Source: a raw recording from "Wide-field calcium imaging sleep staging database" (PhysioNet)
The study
A collection of GCaMP calcium recordings from 12 mice, taken at 16.81 Hz and scored by the authors in 10 s epochs as wake, NREM sleep, REM sleep or artefact, for sleep staging. This is one recording of many, and was not chosen for what it shows; it may be uneventful.

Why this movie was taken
It is one minute from mouse Ms9, picked to hold a change of state if there was one. The authors scored 0-30 s as NREM sleep and 30-60 s as awake; no stimulus is mentioned. Single panel: live widefield view of the whole dorsal cortex, front apparently up; single cells are not resolved. Grey level reports change in GCaMP signal: mid-grey is baseline, white +2.5%, black -2.5%; outside the brain is also black. One contrast is used throughout. The signal is as processed by the authors; the whole-brain mean appears to have been removed, so activity shared by all regions is hidden and regions can look opposed. 504 frames cover 0-60 s (about 0.12 s each), each the mean of 2 recorded frames, enlarged 4-fold. Scale not recorded.

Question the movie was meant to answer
How does the spatial pattern of cortical calcium signal vary over the minute, and does it differ between the scored states?

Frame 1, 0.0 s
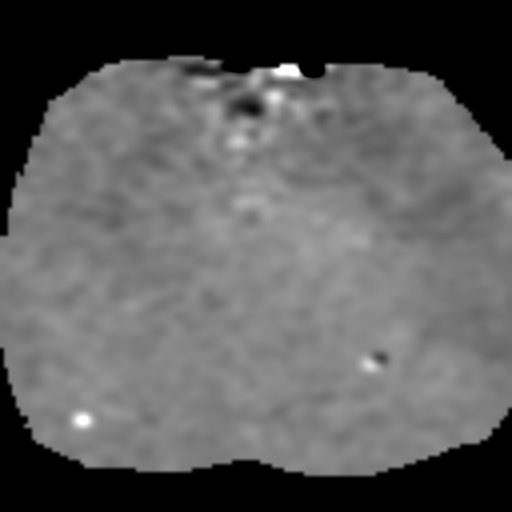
The dorsal cortex of both hemispheres fills the view, from frontal and motor areas at the front, through somatosensory cortex, to retrosplenial cortex at the midline and visual cortex behind. GCaMP reports calcium entering active neurons, probably mainly excitatory ones, so each patch pools the spiking and synaptic activity of many cells and their processes. In NREM sleep, other work shows that cortical neurons alternate between depolarised, firing up states and silent down states, often spreading across cortex as slow waves of about 0.5-4 Hz. On waking, cholinergic and noradrenergic input suppresses this alternation, and activity becomes more local and tied to behaviour. The recording asks whether the regional pattern changes across that transition. Because the shared signal appears to have been removed, a wave engaging all regions equally would not show.

The mouse is now scored as NREM, but the cortex is caught with little regional contrast: most areas sit near baseline, with medial cortex slightly more active than anterolateral cortex of one hemisphere. This could be a lull between waves or a synchronous state hidden by mean removal; one frame cannot decide. The sharp frontal midline spots and two tiny posterior ones are probably vessel or surface artefacts, too compact for regional activity.

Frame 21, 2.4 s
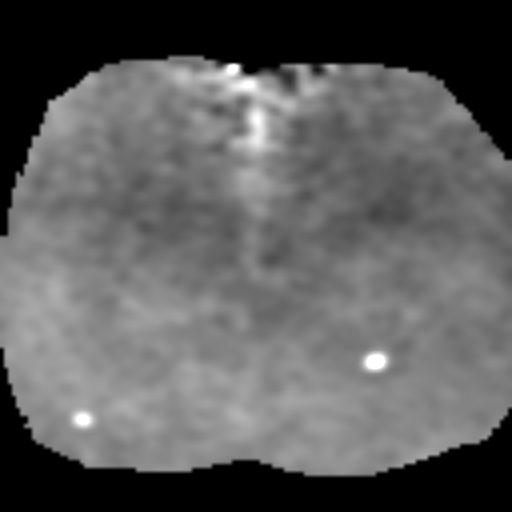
Frontal and motor cortex of both hemispheres fall out of step with the posterior cortex. After a nearly even start, GCaMP signal dips in anterolateral cortex on both sides by about 1.1-1.2 s, then deepens in one hemisphere to about 0.7% below the cortical average by 1.8 s. Somatosensory cortex just behind it is raised by about 0.5% near 2 s. By 2.4 s that same cortex has swung below average and the low zone has moved back and toward the midline, into medial motor cortex of both hemispheres, while the frontal edge begins to recover.

This backward shift over about a second fits a slow wave of NREM sleep, with neurons entering a down state probably from front to back; callosal links and shared thalamic drive could explain the near-symmetry. Because the shared signal is removed, the front could instead merely lag a posterior rise.

The bright frontal midline streak that appears by 2.3 s follows the line of the sagittal sinus, so blood volume or slight movement is likelier there than local firing. One posterior spot switches abruptly and lastingly at 2.0 s, too small and sharp for regional activity.

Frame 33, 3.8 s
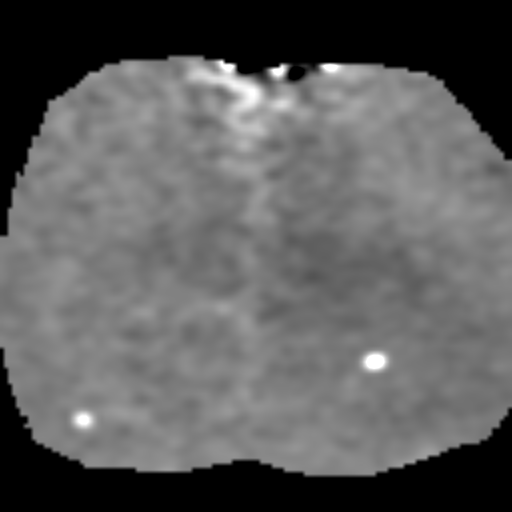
The low-activity zone finishes moving backward, then stalls in medial sensorimotor cortex. Frontal and motor areas largely recover by 2.9-3.1 s, while the dip contracts into paired patches flanking the midline, probably over medial motor and hindlimb somatosensory cortex. In one hemisphere the patch fades slowly; in the other it holds at about half a percent below average, spreads toward lateral cortex from 3.3 s, and is still at full depth at 3.8 s, while frontolateral cortex ahead of it has already become slightly raised. Visual cortex is never strongly low.

The mirrored patches support coupling through callosal or thalamic pathways, with the hemispheres recovering unequally. A front-to-back slow wave still fits the early shift, but nearly a second of steady low signal is long for one down state. Slow indicator decay, or several successive waves favouring the same area, could prolong it. With the shared signal removed, these neurons may simply be less active than the cortex-wide average, not silent.

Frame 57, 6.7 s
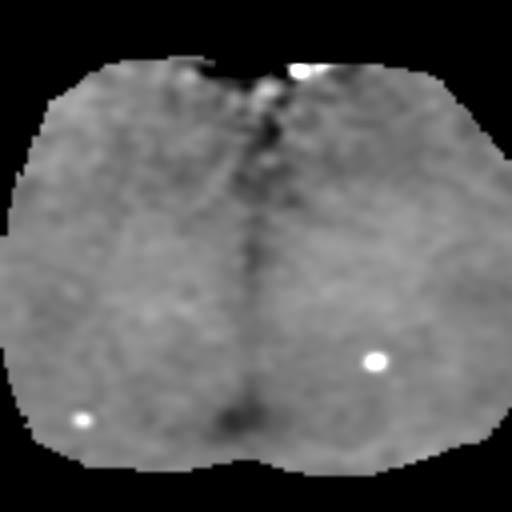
The cortex goes through one more weak, one-sided fluctuation, then settles into near-uniform activity before a midline change appears. By 4.3 s the lingering sensorimotor dip has cleared, and frontal-motor cortex of the same hemisphere has dropped instead by about 0.4%. Medial motor cortex there stays mildly low until about 5 s, without a clear backward sweep, so this is probably a local slow wave, with neurons briefly less active than the cortical average. From 5.2 to 6.5 s regional contrast is slight, meaning either quiet or shared activity.

At 6.7 s, within a single frame, the signal falls along the whole midline and at a posterior midline patch, while somatosensory cortex of both hemispheres rises by about 0.3-0.4% and frontal cortex lies lower. The narrow line follows the sagittal sinus, and the patch probably its posterior confluence. So sudden an onset, about 0.1 s, is too fast for an ordinary blood-volume change. Slight movement could cause it; alternatively, a cortex-wide rise in neuronal calcium, hidden by mean removal, would leave the neuron-free sinus looking low.

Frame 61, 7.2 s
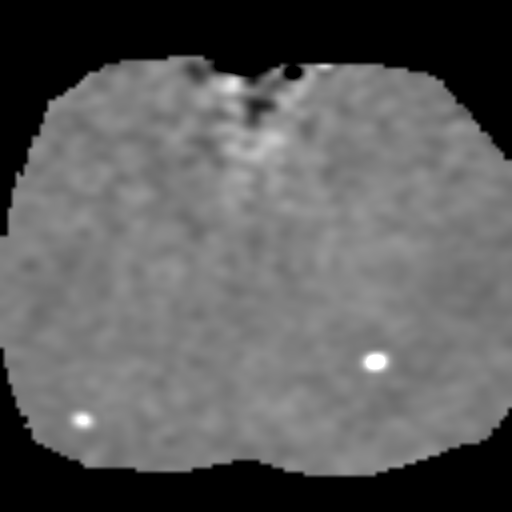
The cortex returns to near-uniform activity within about half a second, with no wave crossing it. The slight somatosensory rise and the lower frontal zone both fade, the frontal zone lingering in one hemisphere until about 6.9 s. Lateral areas of the two hemispheres end nearly level, so neurons are either quiet or fluctuating together, which mean removal would hide.

The midline drop clears unevenly: the posterior patch is gone by 6.8 s, while the line ahead of it fades over the next 0.2 s or so. A hidden cortex-wide calcium rise should have released patch and line together. Slight movement, perhaps with breathing, now seems likelier, though a brief shared neuronal event could contribute. The frontal midline turns mottled and partly high by 7.0 s, probably for the same reason rather than from local firing.

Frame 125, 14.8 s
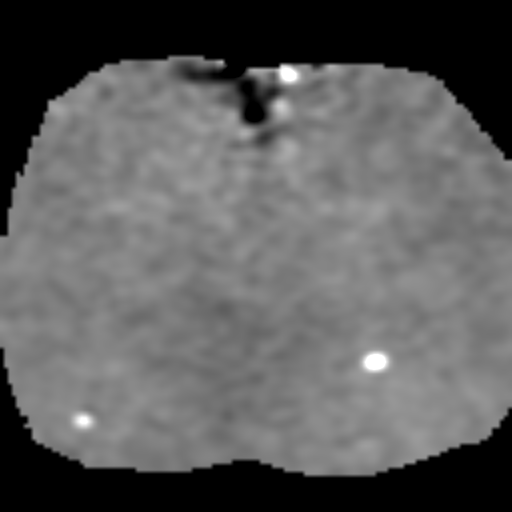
Cortical regions stay nearly in step through this stretch of scored NREM sleep, with nothing as strong as the bilateral frontal dip near 2 s. The clearest departures are brief and mostly one-sided, all in the hemisphere that dipped harder then. A diagonal band from frontal-motor into somatosensory cortex is mildly raised from 8.8 to 9.6 s. Frontolateral cortex dips by about 0.4% at 11.9 s, far lateral cortex is slightly low at 12.3-12.7 s, and a motor-somatosensory band is raised at 13.2-13.8 s. Only a weak rise in somatosensory cortex at 12.4 s is shared by both sides. Small groups of neurons are probably entering up and down states out of step with the rest, as local slow waves; none of these events clearly crosses the hemisphere. Posterior medial cortex, probably retrosplenial, is faintly low at the end.

Low contrast within NREM need not mean lighter sleep, because mean removal would hide slow waves shared by all regions.

The frontal midline low deepens from about 12 s while its mottling rearranges. Its sharp edges favour the sinus, through slow blood-volume change or movement, over neurons falling silent.

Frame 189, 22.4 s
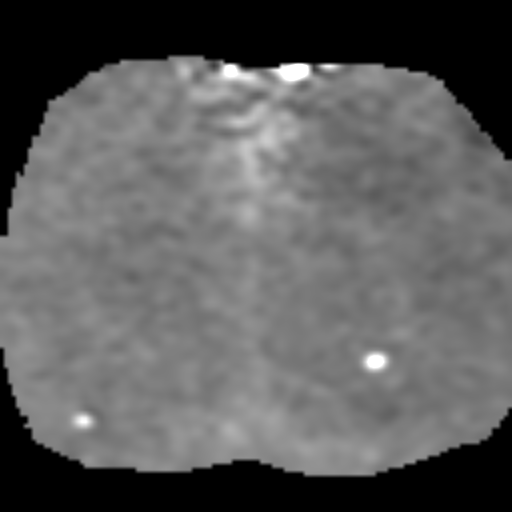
Frontal and motor cortex go through a run of slow-wave-like swings, still within scored NREM. At 15.4-15.6 s frontolateral cortex of one hemisphere dips while visual cortex is raised, mainly on that side. From 15.8 to 16.4 s medial motor cortex becomes more active in mirrored patches, by about 0.6% on that side and less on the other. The sequence then reverses: frontolateral cortex of both hemispheres falls at 17.4-18.5 s, by up to 0.4% on the stronger side, and at 18.7 s a low band lies further back in medial somatosensory cortex. By 19.8-19.9 s medial somatosensory cortex is raised on both sides, followed by a one-sided frontal-motor rise at 20.1-20.8 s.

Neurons here are probably alternating between up and down states, paired across the hemispheres through callosal or thalamic coupling, and the step from frontolateral to somatosensory cortex near 18.5 s is a modest backward shift.

At 21.7-22.1 s motor-somatosensory cortex is low on both sides while the whole midline is high, and at 22.4 s the midline is high again with frontal-motor cortex of one hemisphere low. This roughly reverses the 6.7 s pattern. A hidden cortex-wide fall in calcium could leave the sinus relatively high, but movement or blood volume remains possible.

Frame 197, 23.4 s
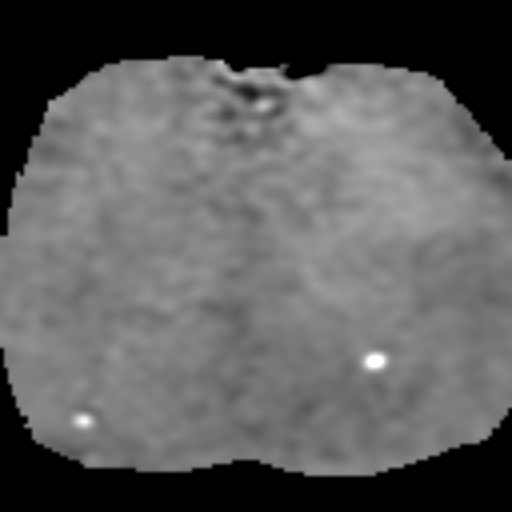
Frontal-motor cortex swings from less active to more active than the rest within about half a second, which fits a slow wave passing from a down state into an up state while the mouse is still scored as NREM. The dip in one hemisphere weakens, returns by 22.8 s, and by 23.0 s lies further back and toward the midline, faintly paired across the hemispheres. Anterolateral cortex of the stronger side is already rising as medial neurons dip. It is clearly raised at 23.3 s, with a weaker rise opposite, and by 23.4 s the raised zone spreads back into somatosensory cortex while posterior medial cortex is slightly low.

This repeats the front-to-back order seen near 2 s, but faster and with a clear rebound, strengthening the travelling-wave reading. The midline stays high during the dip, then turns slightly low as the front rises. A hidden cortex-wide fall and rise in calcium could explain that, though retrosplenial neurons lagging the front, or slight movement, could too.

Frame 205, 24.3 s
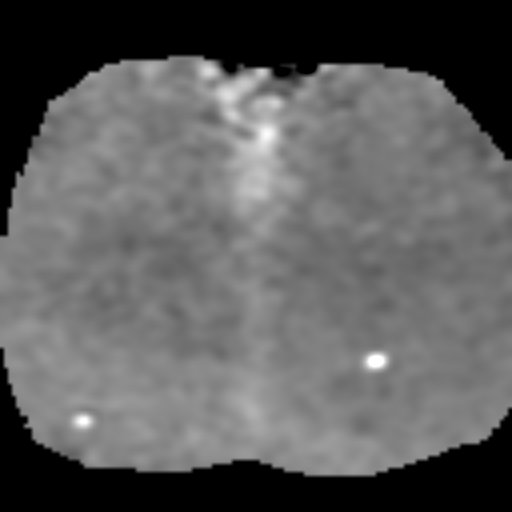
The frontal rise passes backward and fades, and by 24.3 s somatosensory cortex has become less active than the rest in both hemispheres. In the stronger hemisphere, the raised zone shrinks from frontal-motor cortex toward medial somatosensory cortex by 23.7-23.9 s, while visual cortex on that side stays low, then is nearly level by 24.2 s. Posterior cortex ends slightly raised, mainly in the opposite hemisphere. This fits an up state moving backward and giving way to a down state, though the raised zone is not seen crossing into visual cortex, so that area may have risen separately.

The midline climbs unevenly from 23.5 s to a bright frontal band with a faint line running to its posterior end. This again pairs a high midline with low lateral cortex, as at 22.4 s, supporting a hidden cortex-wide calcium fall that leaves the sinus relatively high. The frontal part is broader and much stronger, so medial motor neurons, blood volume or movement may add to it.

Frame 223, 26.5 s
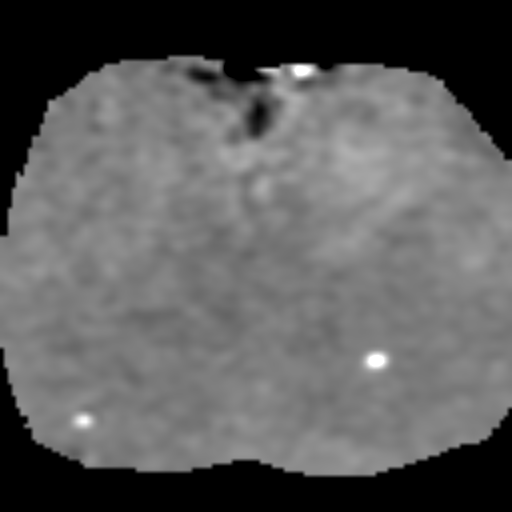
The low phase itself drifts backward, then motor cortex of one hemisphere becomes more active than the rest, still in scored NREM. At 24.4-24.6 s the low includes motor cortex, deepest in one hemisphere; by 25.0-25.3 s it lies in somatosensory cortex of both sides, while frontal cortex ahead of it has become faintly raised. It is nearly gone by 26.1 s. This backward step of a down state over less than a second fits the front-to-back order of the earlier dips.

A raised band then appears in sensorimotor cortex of one hemisphere from 25.8 s, strengthens in medial motor cortex by 26.1-26.3 s and is centred on frontal-motor cortex at 26.5 s, with little matching rise opposite. This is the hemisphere that led at 23.3 s, so its neurons are probably entering another, more local up state. It may have spread forward, but frontal cortex there was already mildly raised, so a local start with several growing patches is also possible.

The frontal midline stays high until 25.8 s, outlasting most of the lateral dip, so a hidden cortex-wide calcium fall is not a sufficient explanation; slower blood-volume change or medial motor activity may contribute. The compact low left at the front by 26.1 s looks more like sinus movement than neuronal silence.

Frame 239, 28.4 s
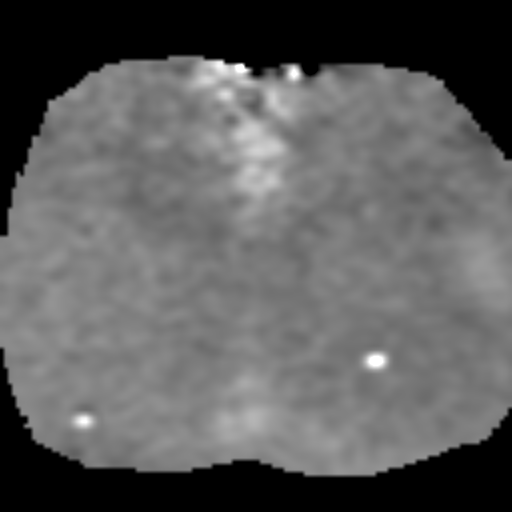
The one-sided up state in motor cortex holds for about a second, then subsides while the mouse is still scored as NREM. Frontal-motor cortex of that hemisphere fluctuates but stays raised, mostly by 0.3-0.6%, until about 27.6 s, with little rise opposite. As it fades, medial somatosensory cortex behind it is raised by about 0.2% at 27.4-28.0 s while the opposite hemisphere is slightly low. The active zone may therefore have slipped back a little within one hemisphere, but no sweep reaches visual cortex, so these neurons probably took part in a local slow wave. By 28.4 s motor cortex is slightly low in both hemispheres, while far lateral somatosensory cortex on the formerly raised side is faintly high.

The midline rises as a thin line at 27.1 s and several times more, strongest at the front and with a posterior patch by 28.4 s. Its first rise overlaps the raised motor patch, so a high midline need not accompany low motor cortex. A hidden cortex-wide calcium fall remains possible, but movement, blood volume or medial motor and retrosplenial activity could contribute. Nothing here clearly marks waking.

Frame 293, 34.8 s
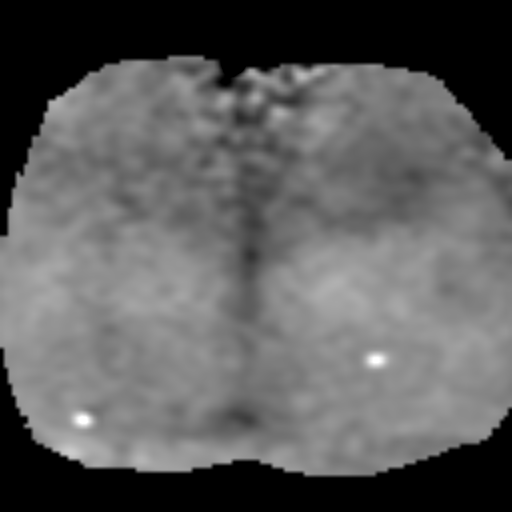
The cortex passes the scored NREM-to-wake boundary at 30 s without an abrupt change in regional pattern. A frontal-motor rise straddles it: from 29.6 to 30.1 s frontal cortex is raised by up to 0.5% in one hemisphere and less in the other, with medial somatosensory cortex low. The same hemisphere rises again at 31.1-31.4 s; the raised zone then becomes paired and lies further back, in motor-somatosensory cortex, at 32.0-32.3 s, leaving frontal cortex slightly low. This is a weak backward shift of the kind seen in NREM, now in scored wake. Frontal-motor cortex is raised again, with posterior cortex low, at 33.2-33.9 s.

By 34.7-34.8 s this has reversed: frontal-motor cortex is low on both sides, more strongly in one hemisphere, while somatosensory cortex behind it is raised, giving the strongest contrast of this stretch. The midline and its posterior patch turn low from 34.4 s, much as at 6.7 s in NREM. A hidden cortex-wide calcium rise, perhaps with arousal or movement, could leave the sinus low and motor neurons merely lagging. The coarse frontal mottling suggests that brain movement contributes. A lingering slow wave is also possible, since scoring in 10 s epochs need not mark the exact moment of waking.

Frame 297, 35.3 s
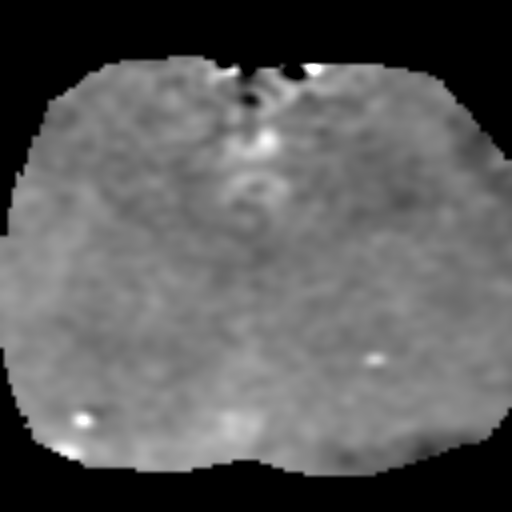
Somatosensory neurons in both hemispheres become slightly more active relative to the rest of cortex, peaking near 35.0-35.1 s, then return almost to the average by 35.3 s. Frontal-motor cortex stays low a little longer, mainly in one hemisphere, and the raised zone does not sweep into visual cortex. A brief bilateral event like this during scored wake could be sensory feedback from a body or whisker movement, or a leftover slow wave. Neither can be confirmed without a record of behaviour.

The midline low deepens by 35.0 s, then reverses: the frontal part turns high at 35.1 s while somatosensory cortex is still raised, and the posterior patch turns high by 35.3 s. A hidden cortex-wide calcium rise should have released the midline together, so it is not enough alone. The rearranging frontal mottling and a new low rim behind one hemisphere point to brain movement, too fast for an ordinary blood-volume change.

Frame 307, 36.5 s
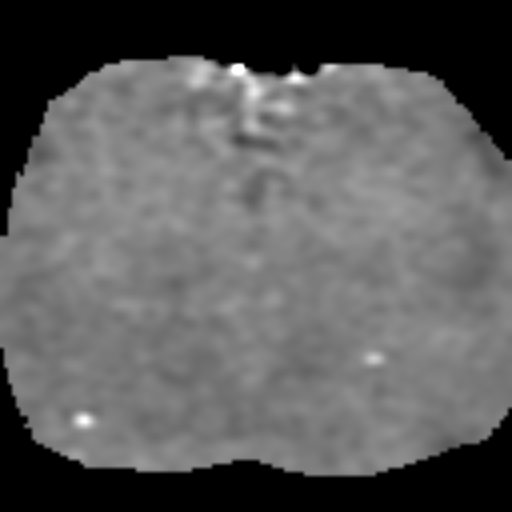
The disturbance near 35 s recurs once as a very brief pulse, after which frontal-motor cortex recovers. At 35.4 s somatosensory cortex of both hemispheres jumps by about 0.4% and the midline falls, with a thin side branch low, and by the next frame, about 0.1 s later, both have largely returned. In transgenic mice even the fastest GCaMP6 line measured takes about 0.14 s to fall by half (PMC4177405), so so complete a return is hard to ascribe to neuronal calcium alone; brain movement or a pulse in the veins is likelier, and may add to the longer event just before.

Frontal-motor cortex stays low until about 35.7 s, more in one hemisphere, and recovers by 36.1 s with no clear wave sweeping back. By 36.3-36.5 s its neurons are faintly more active than average on both sides, while posterior cortex is slightly low. Such shallow contrast fits weak, local activity, but similar lulls occurred in NREM, so it does not identify the state.

The midline rises along its whole length by 35.9 s, and at 36.1 s the same side branch is high before both fade. It looks like a vein draining into the sinus, which strengthens the vascular reading over medial neurons firing. The low posterior rim fades too, so movement is probably subsiding.

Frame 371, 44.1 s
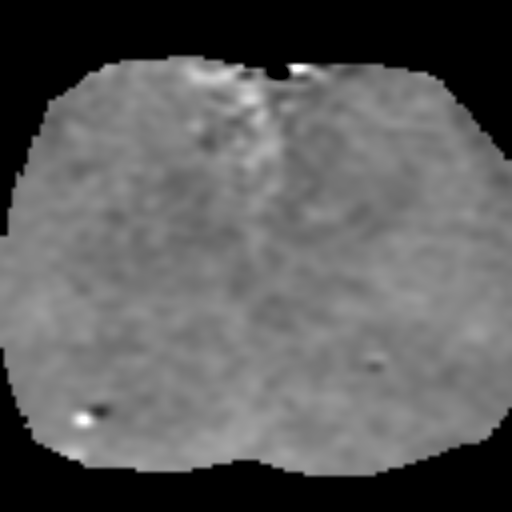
Frontal-motor neurons of one hemisphere swing repeatedly while the opposite side changes little, in scored wake. They are raised by up to 0.5% at 37.6-37.9 s and again near 38.6 s, fall to about 0.4% below average at 39.5 s, then rise again at 40.2-40.4 s. This could be motor activity accompanying movement, but the same hemisphere swung in NREM, so it does not separate the states. By 43.5-44.1 s medial motor-somatosensory cortex is low in a shallow pair.

Brief disturbances then dominate. A deep low band along the posterior edge appears for one frame at 41.6 s, with a frontal rise, and again at 42.1 s. At 42.9 and 43.5 s the midline and its posterior confluence fall while somatosensory cortex rises, more in one hemisphere, as at 35.4 s. The edge band lies roughly where the transverse sinus runs and is sharply bounded, so movement or a vascular change is likelier than visual neurons falling silent; mean removal could then exaggerate the frontal rise.

One compact posterior spot fades while another gradually gains a low partner between about 38 and 44 s, which suggests a slow lasting shift of the brain or surface, perhaps from body movement in the awake mouse.

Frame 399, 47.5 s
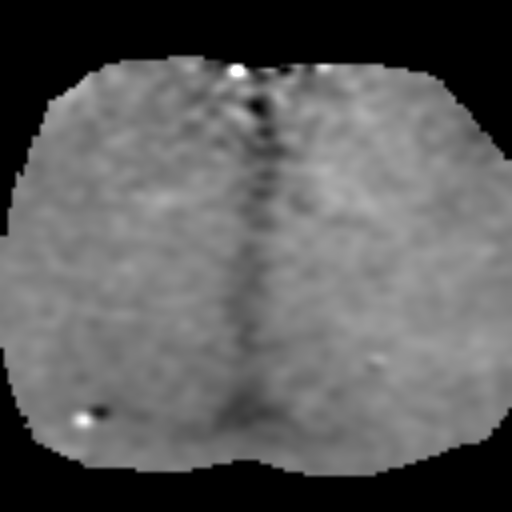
Frontal cortex of both hemispheres becomes more active than the rest, and the raised zone then moves backward, in scored wake. The shallow low in medial motor-somatosensory cortex ends at 45.2-45.3 s. Frontal-motor cortex rises by about 0.35-0.45% on both sides at 45.5-45.6 s while visual cortex is about 0.3% low; medial somatosensory cortex follows from 45.7 s and peaks at 46.3-46.4 s, when frontal cortex has returned to average. This shift over about 0.8 s resembles the front-to-back order of the NREM events. Slow waves also occur in resting wakefulness in other work (PMC5401891), so a residual wave in a drowsy animal is possible, as is motor activity followed by sensory feedback. A weaker rise then remains mainly in motor cortex of one hemisphere, strongest at 47.5 s.

The frontal midline is high at 44.7 s. From 46.5 s a low line develops along the midline, deepening over about a second and flaring at its posterior end by 47.5 s. That shape fits the sagittal sinus meeting the transverse sinuses, strengthening the vascular reading over retrosplenial silence. More blood in the sinus would fit its slow build-up; a hidden cortex-wide calcium rise, perhaps with arousal, is an alternative.

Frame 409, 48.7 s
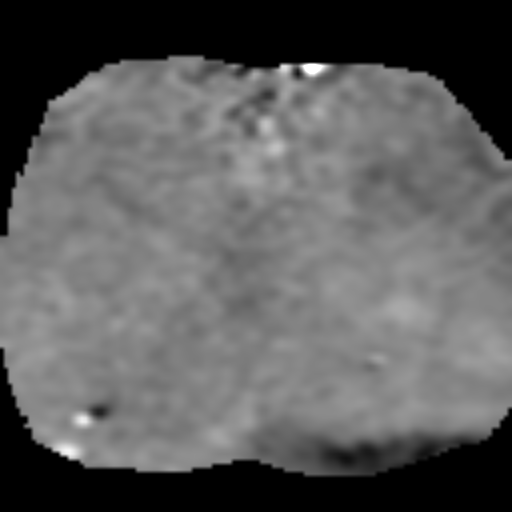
The large veins dominate this second of scored wake, and somatosensory cortex pulses with them. The sagittal sinus and its confluence are low throughout, but the low deepens and relaxes at almost every second frame, at 47.7, 47.9, 48.2 and 48.4-48.6 s. The steady part, building since 46.5 s, fits slow venous filling or a sustained shift. The fast part could be breathing or another body rhythm pulsing the veins or brain; it alternates as fast as this frame rate can show, so its true rate is uncertain. A thin, tapering branch running into one frontal-motor area at 48.4-48.6 s is vein-like.

At 48.2, 48.4 and most strongly 48.6 s, somatosensory cortex of both hemispheres rises with the sinus low, by up to about 0.45%, and at 48.7 s it has dropped back to under 0.2%. That is faster than GCaMP usually decays, so movement or a light change exposed by mean removal probably explains much of it, with little neuronal calcium required.

By 48.7 s the sinus and branch lows are mostly gone, and a deep low band lies along the posterior edge of one hemisphere, much as at 41.6 s. It probably reflects movement or transverse sinus change rather than silent visual neurons. Frontolateral cortex on that side is mildly low.

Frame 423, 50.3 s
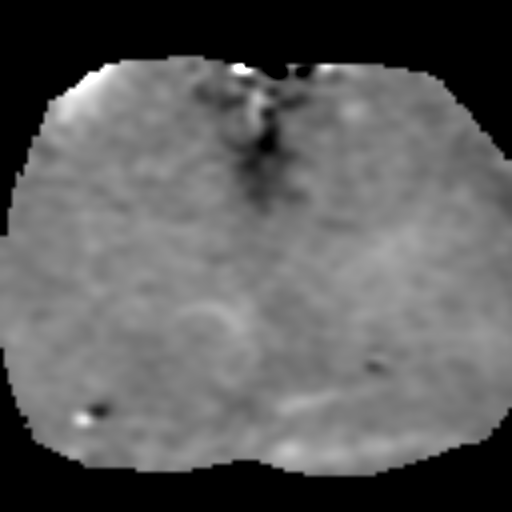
Somatosensory cortex of both hemispheres lies above frontal-motor cortex at 48.8-49.1 s, in scored wake, while the sagittal sinus goes low along its length. The same pattern appeared at 6.7 s in NREM and at 34.8 s, so it does not mark one state. The rise fades by 49.2-49.3 s, as visual cortex becomes mildly raised until about 49.7 s. Because the posterior edge is still disturbed at first, it is not clear whether neuronal activity moved backward into visual cortex. A hidden cortex-wide calcium rise, with frontal neurons lagging, could contribute, but the midline and edge change from frame to frame in a way that calcium cannot easily follow.

Vessels and movement then dominate. At 49.4 s the midline flips to high, brightest at the front and at the posterior confluence, and somatosensory cortex turns low. After a calmer half second, a deep, branched low appears in the frontal midline at 50.3 s, arising within about 0.2 s. The frontolateral edge of one hemisphere brightens at the same moment, and thin curved lines, probably vessel margins, appear posteriorly. Abrupt brain movement, perhaps with body movement, is likelier than medial motor neurons falling silent.

